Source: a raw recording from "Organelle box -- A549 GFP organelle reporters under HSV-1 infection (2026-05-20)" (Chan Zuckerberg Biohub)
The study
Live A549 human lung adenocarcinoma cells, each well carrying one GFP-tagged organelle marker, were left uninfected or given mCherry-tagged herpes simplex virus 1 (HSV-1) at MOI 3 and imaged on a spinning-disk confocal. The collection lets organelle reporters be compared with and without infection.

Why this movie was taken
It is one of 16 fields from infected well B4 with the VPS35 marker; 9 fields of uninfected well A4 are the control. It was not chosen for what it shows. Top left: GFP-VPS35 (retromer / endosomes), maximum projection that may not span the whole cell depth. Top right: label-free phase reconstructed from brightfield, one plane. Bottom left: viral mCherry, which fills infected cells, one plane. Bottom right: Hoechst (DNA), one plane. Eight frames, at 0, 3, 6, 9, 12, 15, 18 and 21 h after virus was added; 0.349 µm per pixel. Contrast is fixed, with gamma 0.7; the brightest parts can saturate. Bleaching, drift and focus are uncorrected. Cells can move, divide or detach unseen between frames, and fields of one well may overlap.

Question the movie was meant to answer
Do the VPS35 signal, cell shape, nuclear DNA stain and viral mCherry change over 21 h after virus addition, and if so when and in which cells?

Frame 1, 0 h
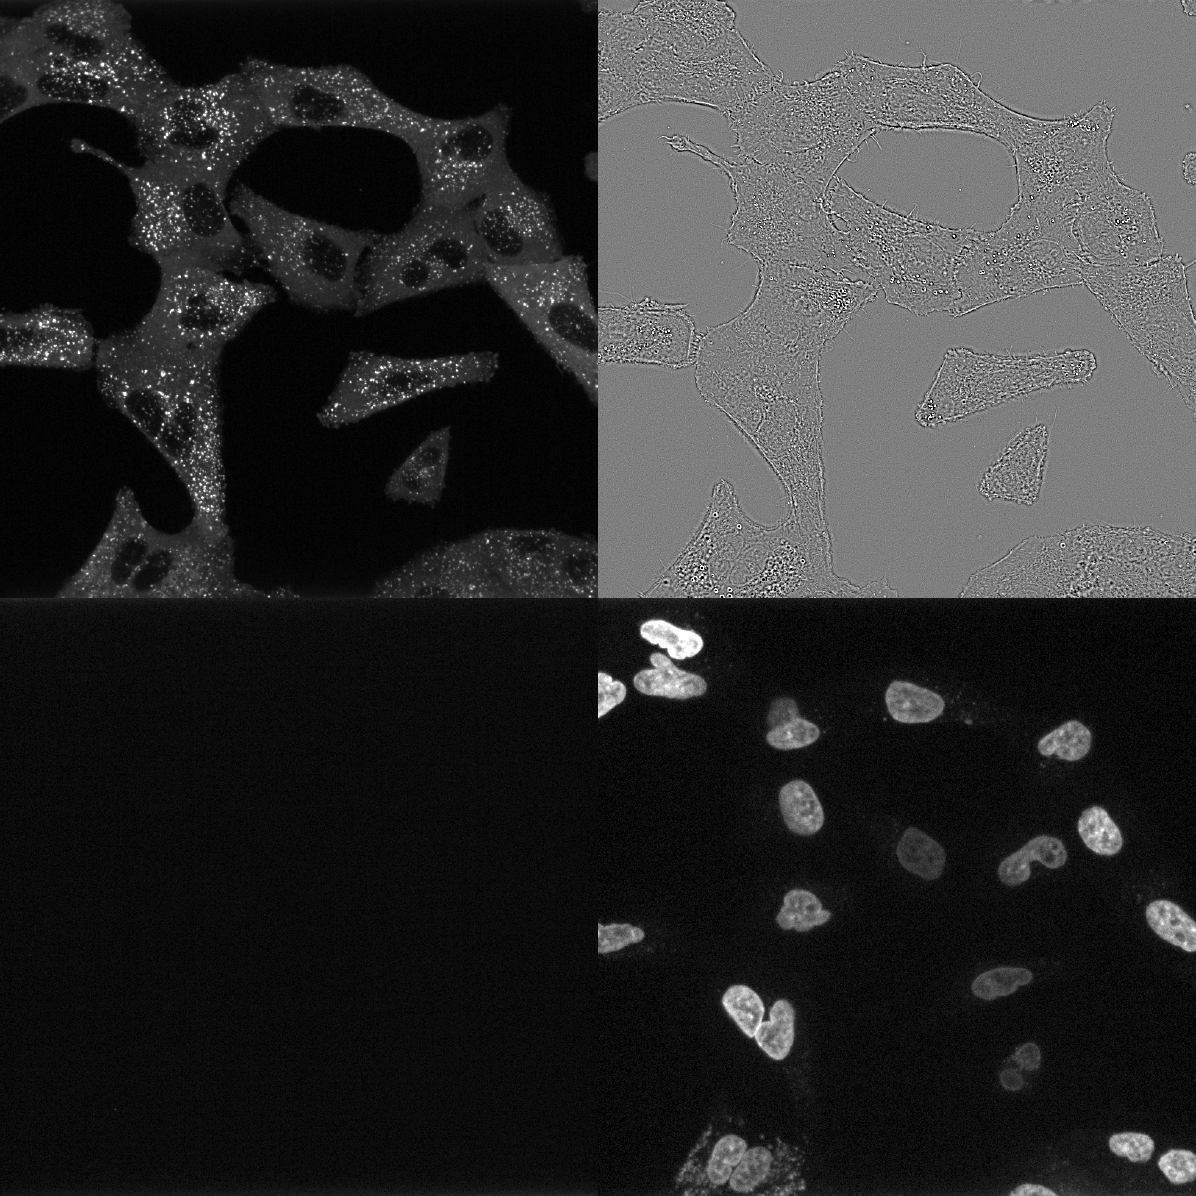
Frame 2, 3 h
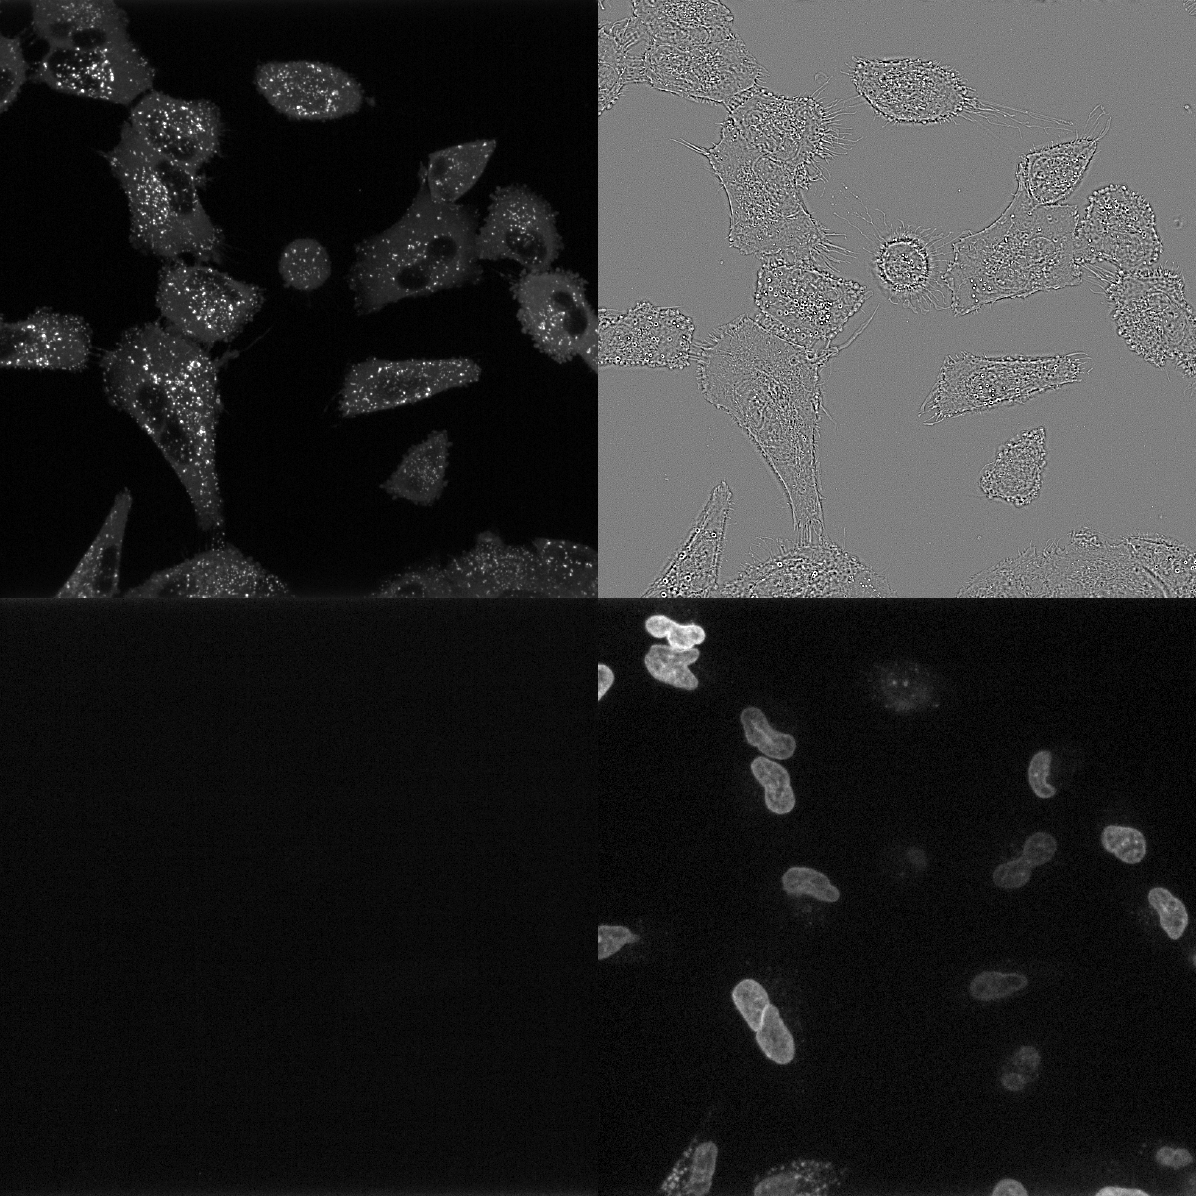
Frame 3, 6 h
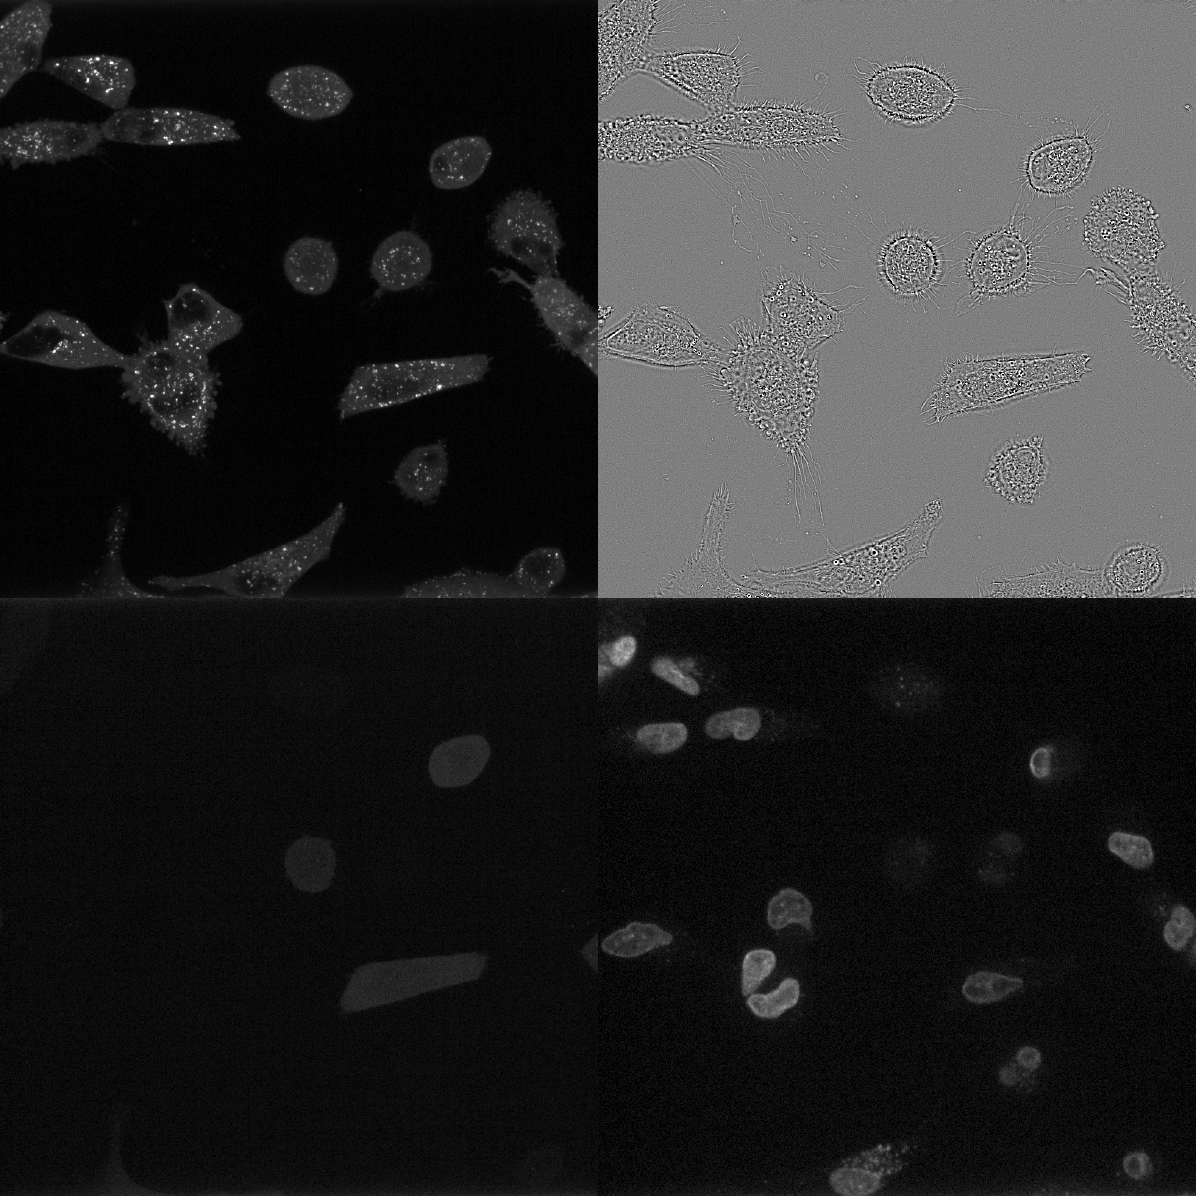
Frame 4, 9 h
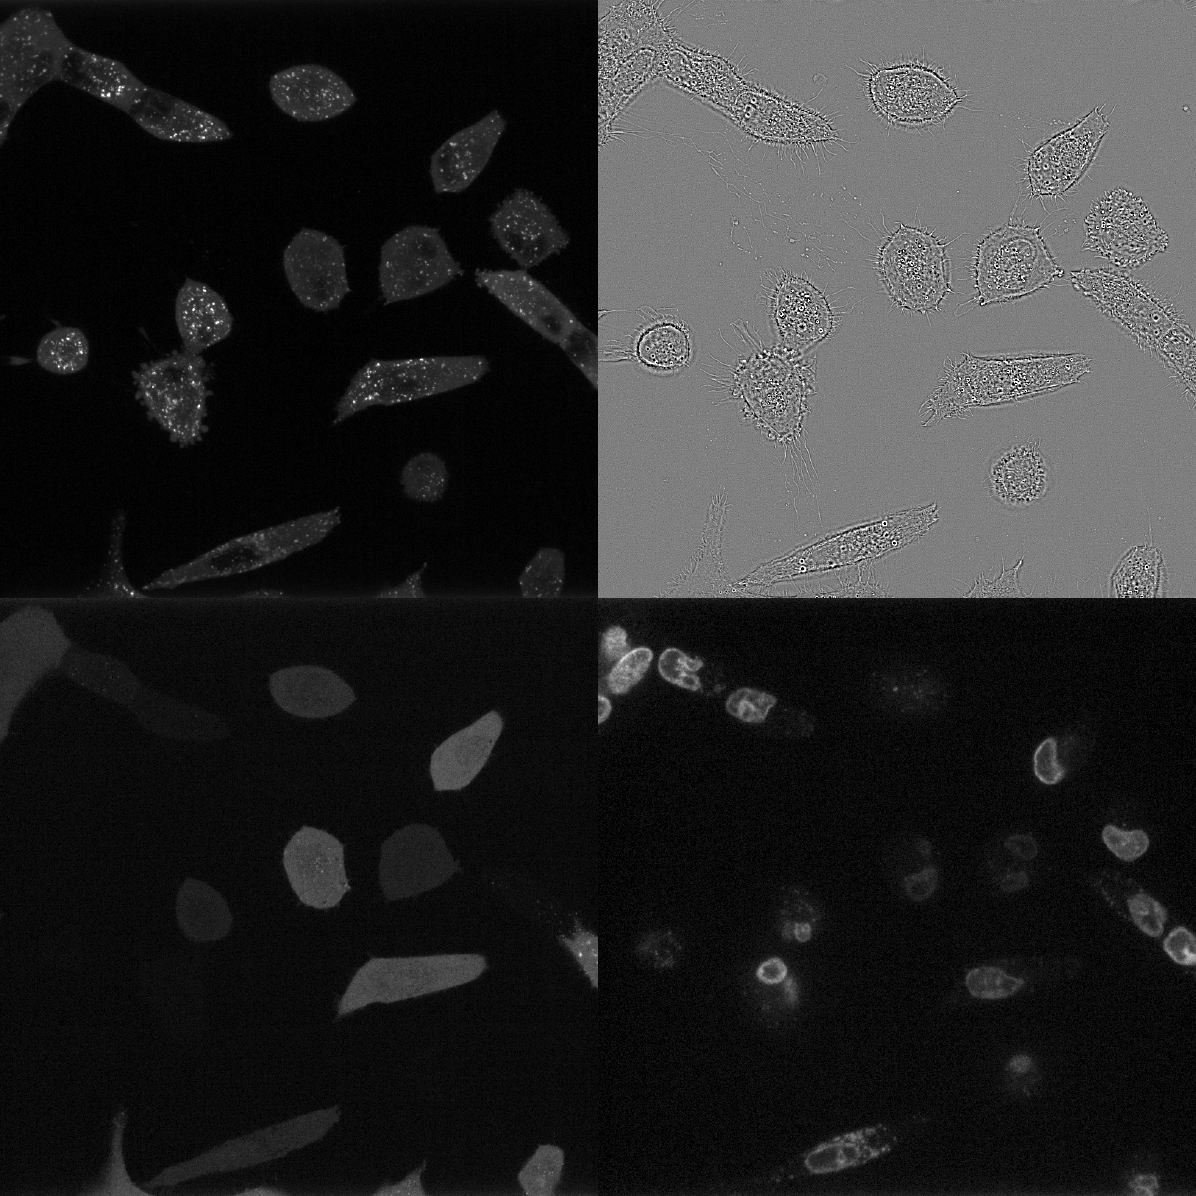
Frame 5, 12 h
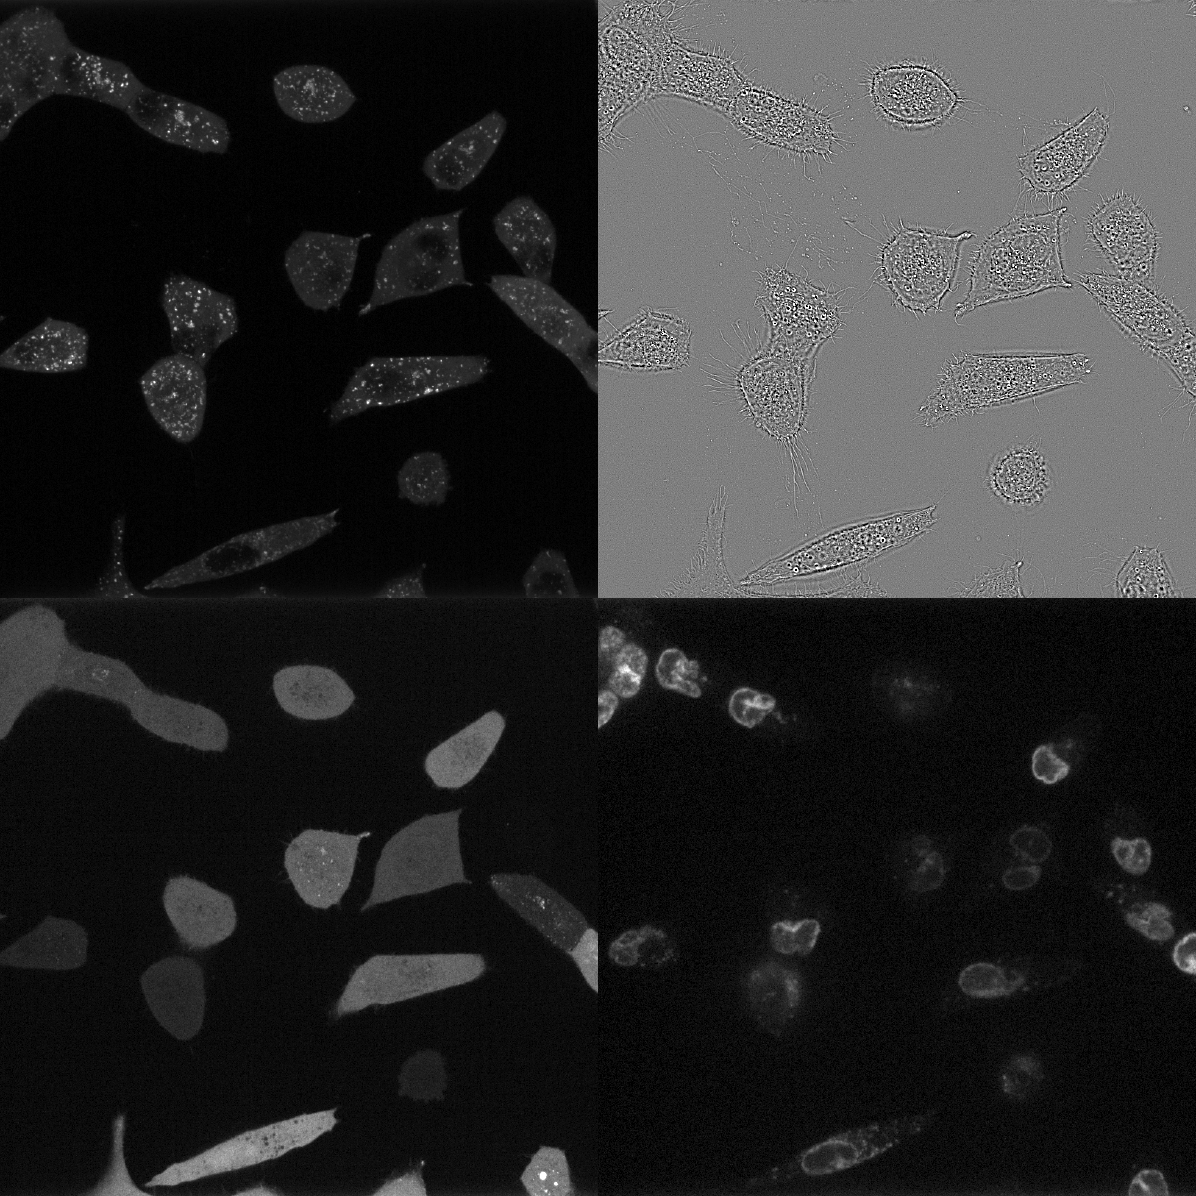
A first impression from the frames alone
Networked cells contract nearly together before the viral reporter appears, while cells already isolated contract least. Seen in frames: between 0 and 6 h the network breaks up and its cells round or narrow, and cell-covered area falls by about half. Clear mCherry is present in only about three cells at 6 h and its onset is spread over 6-15 h. The elongated cell, one of the first to express mCherry, stays spread, and the small isolated cell hardly changes. Known: HSV-1 gD binds nectin-1, an adherens-junction protein, and uninfected fields here spread over the same hours. Inference: a near-synchronous response that does not follow reporter onset but does follow prior cell-cell contact points to entry, inoculum or junction signalling rather than to the level of viral gene expression in each cell.

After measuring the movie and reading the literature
Infected cells shrink before the virus reporter shows
In four of four fields from a well given herpes virus, the lung cells lost about a third to a half of their spread area within six hours, mostly before the virus's red marker was clear, but all four cells that began without a touching neighbour shrank too, so a role for cell-cell contact is not shown.

What is untested comes first. The cause of the contraction, and any role of junctions, cannot be decided here: one infected well, one control well, no stated mock inoculum, no inactivated virus, no junction marker.

What is seen is early contraction. In the main field GFP-covered area falls 49% from 0 to 6 h, at every threshold tried. Three other infected fields lose 34-45%; two control fields gain about 20%. The GFP is a projection that may miss thin edges, but single-plane phase shows the same outlines and retraction fibres, so projection or display does not produce it. No mCherry is measurable at 3 h; at 6 h 3 of 10 followed cells are clearly red.

The first reader's two stronger claims hold less well. Cells do not contract nearly together: by 3 h, 6 of 10 followed cells had shrunk by over 20%, one to a quarter, while others had not shrunk and did so later. Isolation is not protective in general. Here the elongated and small cells lose only 24% and 23% by 6 h, as reported, and the small one reaches -43% at 9 h. In B4_8 a cell with no touching neighbour drops from 582 to 209 um2 by 3 h, and another loses over half by 6 h. All four such cells shrank. I narrow this: the first B4_8 cell had thin threads at 0 h and the second was touched by an incoming cell at 3 h, so there is one near-clean counter-case.

Contraction and reporter may be linked, but weakly. N3 and N2, the two most contracted at 3 h, are among the first three red cells, yet the ten-cell trend is not significant (rho -0.56, p 0.09) and depends on single cells. N5 shrank without red by 9 h; N4 had not shrunk by 3 h but was red at 9 h; pooled cell size did not follow mCherry. N3 and N4 re-spread as mCherry rose, which a simple progressive cytopathic effect would not predict.

My reading, an inference at about 70%, is ordinary early HSV-1 contraction, timed separately in each cell, with the fluorescent protein lagging. An inoculum effect (about 15%) and contact signalling (about 10%) remain.

The nearest paper I opened, PMC6249643, reports HSV-1 effects in live HeLa from 8-10 h without sampling 3-6 h. PMC5671993 reports reporter onset varying by more than 3 h. What is left as new is only the 3-6 h timing in A549 cells of one well. Mock and inactivated virus, imaged every 10 minutes, would decide.

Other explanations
1) Contact- or junction-dependent entry signalling: about 10%. Seen, for: two isolated cells here lose 23-24% by 6 h, field 49%. Against: in B4_8 a cell isolated by body contact collapses 64% by 3 h, and a second loses over half by 6 h; contacted N4, N9, N10 did not shrink much by 3 h. Limits: the first B4_8 cell had thin threads towards the second at 0 h, and the second was touched at 3 h, so only one near-clean counter-case exists.
2) Inoculum, medium change or well difference without infection: about 15%. For: one well each, no mock inoculum stated, contraction leads the reporter, and some cells re-spread. Against: field area does not recover by 21 h (main 0.224, B4_8 0.309, B4_0 0.333, B4_4 0.321), and reporter follows in nearly all cells.
3) Size floor for small cells: may explain the small cell only; initial area did not predict loss (rho -0.24, p 0.51, n=10), and the 969 um2 elongated cell was not small.
4) Artefact (projection, focus, bleaching, threshold, edge crossing): under 5% as the main cause. The GFP projection may miss thin edges, but single-plane phase shows the same outlines and fibres, three thresholds agree, and controls under the same display grow.

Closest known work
Nearest: PMC6249643 (passages read), live label-free imaging of HSV-1-GFP in HeLa, MOI 10. Same: HSV-1 shape change in live cells. Differs: CPE reported from 8-10 h (HSV time points 0, 8, 10, 12, 14, 16 h, so 3-6 h was not sampled); no contact analysis. It also reports vaccinia-induced shrinkage near 100 min.
PMC5671993 (passages read): mCherry HSV-1 at MOI 5, onset differs by more than 3 h between cells; same: asynchronous reporter; differs: no shape data in the passages read.
PMC5215335 (passages read): pUL7-pUL51 stabilises focal adhesions; mutant-infected HFF cells smaller and rounder at 8 h than wild-type-infected or uninfected; same: rounding and adhesion; differs: fixed, later, other cells.
PMC5850386 (review passages read): gD/receptor binding activates Cdc42 and RhoA, gB uses myosin IIA at entry; a possible route, untested here.
PMC5425256 (abstract in search; opened, terms not found): vaccinia F11, ROCK contraction from 2 h; different virus.
Left as new: only the timing in these A549 cells, with contraction by 3-6 h ahead of visible reporter, in one well.

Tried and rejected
Threshold and bleaching artefact: rejected. Contact protection: tested in the four cells free of body contact at 0 h; all shrank. Reporter-contraction link: ten cells, not significant, sensitive to single cells. Component size against mCherry: no relation; this tests size at that time, not loss. Initial area against loss: rho -0.24, p 0.51. Cannot be scored: isolated control cells (one only, A4_5, 582 um2, joins neighbours by 3 h and does not shrink by eye); contact length per cell; upper-left cells of the main field, not followable from 3 to 6 h; the other 12 infected fields.

